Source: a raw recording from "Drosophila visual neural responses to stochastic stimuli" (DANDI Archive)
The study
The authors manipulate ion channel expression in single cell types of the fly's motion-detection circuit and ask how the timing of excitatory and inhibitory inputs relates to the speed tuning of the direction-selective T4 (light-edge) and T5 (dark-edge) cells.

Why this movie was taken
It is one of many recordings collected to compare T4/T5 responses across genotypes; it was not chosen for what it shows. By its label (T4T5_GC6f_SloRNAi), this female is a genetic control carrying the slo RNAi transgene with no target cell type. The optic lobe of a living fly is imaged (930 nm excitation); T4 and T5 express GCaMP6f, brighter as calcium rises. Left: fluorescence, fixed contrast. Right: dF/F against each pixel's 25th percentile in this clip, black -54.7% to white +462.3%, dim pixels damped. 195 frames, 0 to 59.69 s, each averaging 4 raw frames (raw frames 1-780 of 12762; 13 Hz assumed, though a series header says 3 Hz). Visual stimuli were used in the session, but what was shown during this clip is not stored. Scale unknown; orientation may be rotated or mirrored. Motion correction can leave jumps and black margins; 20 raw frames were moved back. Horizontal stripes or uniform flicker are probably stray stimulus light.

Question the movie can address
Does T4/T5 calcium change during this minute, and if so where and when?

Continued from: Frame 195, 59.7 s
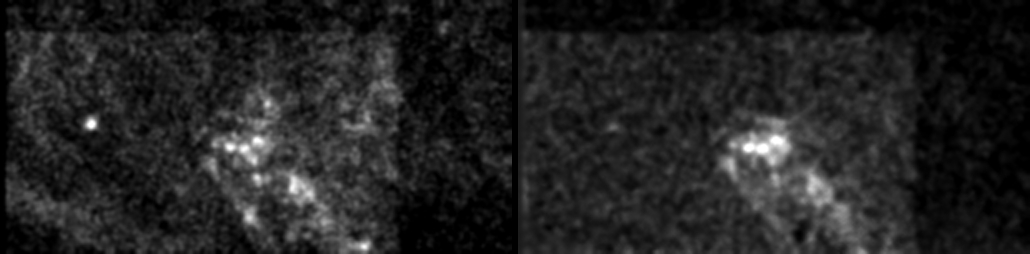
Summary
T4 and T5 neurons compute motion direction by combining excitation and inhibition that arrive with different delays from neighbouring visual points. Calcium rises when effective motion drives them, and GCaMP6f reports it. In this control fly, expected to keep normal Slo potassium channels, their processes rested near baseline at first, apart from a weak local rise at 0.6 to 1.5 s. Bursts then began at about 9.2, 23.1, 32.9, 45.2 and 57.5 s, the last still strong when the clip ended. Between bursts calcium cleared and the cells fell quiet for several seconds.

Within bursts, bouton- or dendrite-like clusters and thin neurites rose and dimmed within fractions of a second to about a second, as neighbours took over. In the first, second and fifth bursts the main cluster advanced inward from the lower border, reaching the upper border in the first two; in the third and fourth it ran from the upper border through the centre and down. Landmarks stayed in place, so the sweeps are not alignment errors, though brief focus changes may sharpen a few losses.

A field-wide glow, added about equally to dark and bright tissue and so probably stray screen light, rose with the first, third and fifth bursts and fell around the second and fourth. Light and dark edges in turn, two sweeping one way and two the other before the first repeats, would explain this. T4 prefers light edges and T5 dark ones (PMC7069908), so the bursts were probably led by T4 and T5 alternately.

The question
Yes for when, partly for where. T4/T5 calcium clearly changes during the minute, in five bursts starting roughly 10 to 14 s apart. Clusters and neurites far above the quiet field appear at 12.3, 23.7, 33.5, 46.8 and 59.4 s, in raw fluorescence as well as dF/F. The series at 11.1 to 13.2 s and 45.5 to 47.7 s best show activity crossing the tissue, in opposite directions. Three other control flies burst in the same order within about two seconds of these times, so the activity follows a programmed stimulus. The clip cannot assign processes to T4, T5 or a layer, the edges are inferred from stray light, and direction selectivity and channel effects cannot be tested in it.

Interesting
1. Neurites and a separate cluster were active together at 12.3, 23.7, 33.5 and 46.5 s, and the active neurite often stepped sideways as the cluster moved. They may be axons and the dendrites or terminals of the same columnar cells. Moderately sure of the pairing, unsure of the wiring; sparse labelling with volumetric imaging would test it.

2. Bursts paired a rising glow with one sweep and a falling glow with the next in the same direction, then both repeated in reverse. Fairly sure of the order and of the glow, less sure that it means light and dark edges; the stored stimulus, or edges of known sign and direction in the same plane, would test it. Subtypes preferring opposite directions could take part in the two pairs of sweeps.

3. Neuropil in one lower corner responded strongly in the three bursts with rising glow but only weakly in the other two. It stayed above half its peak for about 2.5 s in the third burst, against about 1 s in the first and fifth, when the order was opposite. Light-edge-preferring T4 processes with direction-dependent responses could do this, as could an edge crossing more of their receptive fields in turn. Moderately sure of the difference, unsure of the cause; repeated edges at several speeds would separate these.

